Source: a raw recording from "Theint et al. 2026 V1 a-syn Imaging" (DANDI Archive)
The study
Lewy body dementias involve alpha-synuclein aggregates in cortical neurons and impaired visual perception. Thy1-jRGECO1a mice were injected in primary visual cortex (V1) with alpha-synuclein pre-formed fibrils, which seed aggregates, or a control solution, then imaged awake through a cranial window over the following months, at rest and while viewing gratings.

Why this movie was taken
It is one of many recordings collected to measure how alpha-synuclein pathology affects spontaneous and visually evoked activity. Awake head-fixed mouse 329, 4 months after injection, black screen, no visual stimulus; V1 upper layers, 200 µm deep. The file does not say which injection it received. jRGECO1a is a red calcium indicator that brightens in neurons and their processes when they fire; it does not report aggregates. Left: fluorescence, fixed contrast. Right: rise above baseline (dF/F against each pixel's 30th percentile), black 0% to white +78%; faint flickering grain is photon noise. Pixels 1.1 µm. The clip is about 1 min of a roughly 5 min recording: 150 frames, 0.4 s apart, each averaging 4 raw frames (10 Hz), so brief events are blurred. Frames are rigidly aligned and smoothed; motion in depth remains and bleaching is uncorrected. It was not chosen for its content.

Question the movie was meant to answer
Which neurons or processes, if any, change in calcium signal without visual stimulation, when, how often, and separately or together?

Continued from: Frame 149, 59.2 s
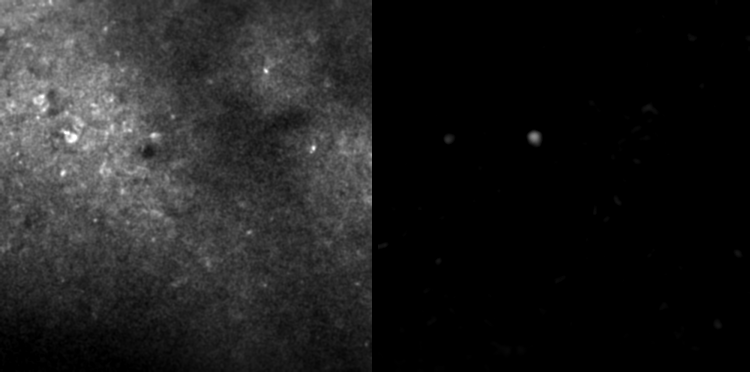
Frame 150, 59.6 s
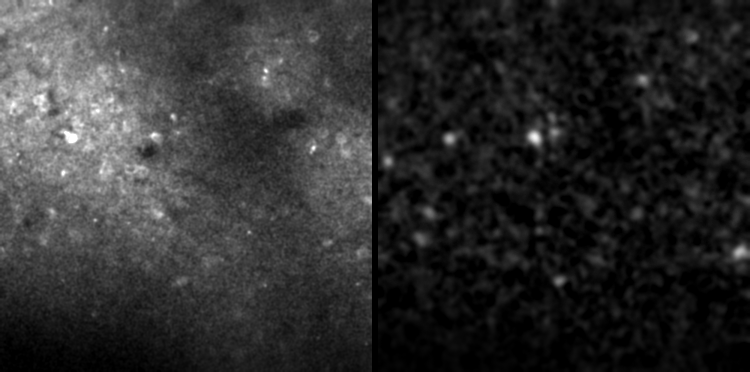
Shared input returns as the clip ends: neuropil climbs from about 13% below its usual level at 59.2 s to slightly above it at 59.6 s, and raised somata go from one to about eight. The fixed puncta did not dim in the quiet second before, so that loss was probably a real pause in the input to this patch.

The sustained neuron above the central dark spot rises again from about 54% to 73%. Its dimming at 59.2 s was therefore partial clearance after its spiking slowed, and it now probably fires with the rest. The far-edge cell and the lower-field soma that had been active with it also return, to about 61% and 39%, and the cluster's lower-edge soma reappears weakly. A soma in the bright cluster stays modestly raised through both frames; its gain here is only that of the mesh around it.

The clip ends with sparse firing loosely tied to shared bouts: neuropil rises and falls together across the field, while different small sets of neurons join each time. The injection's effect cannot be judged here.

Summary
In this V1 patch, mostly excitatory neurons admit calcium when they spike and then clear it, so jRGECO1a reports recent firing. Bursts here fall on average to about 43% of their peak in one 0.4 s frame and to about 20% after 0.8 s, in line with the 110–180 ms half-decay reported for such mice (PMC6181368). With no visual stimulus, the network alternated between shared bouts and quiet spells. Neuropil, which pools many dendrites and axons, rose and fell together across the field, from about 16% below to 10% above its usual level, with peaks near 3.2, 14.8, 24.8, 27.6, 30.4, 33.6 and 51.2 s and near-silent troughs at about 21.6, 23.2, 25.6–26.4, 30.8–31.6, 42.0, 45.6 and 58.8–59.2 s.

These swings are probably neural. Small fixed puncta keep their brightness while the haze around them drops by about 17%, which reduced light collection would not allow, and outlines of inactive cells hold, so depth shift is not needed. On average one soma was raised in the deepest troughs and about eight at the peaks.

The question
Yes, largely. Many somata change without visual stimulation, each in short bursts. The ring-shaped cell beyond the dark band fired repeatedly, most strongly at 37.2–38.0, 41.6 and 42.8 s; a cluster soma at 27.2–28.0, 38.4–39.2, 40.0 and 43.6 s; a soma at the cluster's lower edge at 6.0–7.6, 39.6, 51.2 and 54.0 s. Firing was neither fully separate nor synchronous: the number of raised somata followed neuropil (correlation 0.5), most strikingly at 50.4–51.2 s when about 18–19 joined, but each bout recruited a different set with staggered timing. Some cells fired over quiet mesh (36.0–38.8 and 46.0 s). Neuropil as a whole changed clearly; single neurites less so, although a short process beside the ring cell brightened with it. Spike rates remain unresolved because 0.4 s averaging blurs brief events. Similar swings occur in four other recordings of this dataset, two of them from other mice, and no injection effect can be inferred.

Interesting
One neuron above the central dark profile stayed raised far longer than most (52.8–59.6 s, with a partial dip at 56.0–56.4 s), and two cells about 160 µm or more away were active over much of the same period. Sustained shared input is likelier than impaired calcium handling in one cell, because it dipped and recovered within a second and its companions did so too. Elevation is nearly certain; the cause is a guess. Targeted electrical recording, then aggregate staining of these cells, would separate these.

Neuropil and somata were usually coupled but came apart both ways: the mesh was high at 15.2 s with almost no raised soma, and a cluster soma fired at 46.0 s while the mesh was still about 9% down. Incoming axonal or dendritic activity may sometimes fail to drive local cells. I am fairly sure of the second case and moderately sure of the first. Increased spontaneous activity and synchrony followed fibril seeding in somatosensory cortex (PMC8643497), so this coupling would be worth comparing once the injection is known, with pupil and locomotion tracking.

Small puncta stayed bright and in place with little calcium change. They are probably lysosomal jRGECO1a, which is unresponsive and co-localises with LAMP-1 in other V1 tissue (PMC4846379) and also accumulates in Thy1 lines (PMC6181368). Identity is not shown here; a z-stack and LAMP-1 staining would tell.

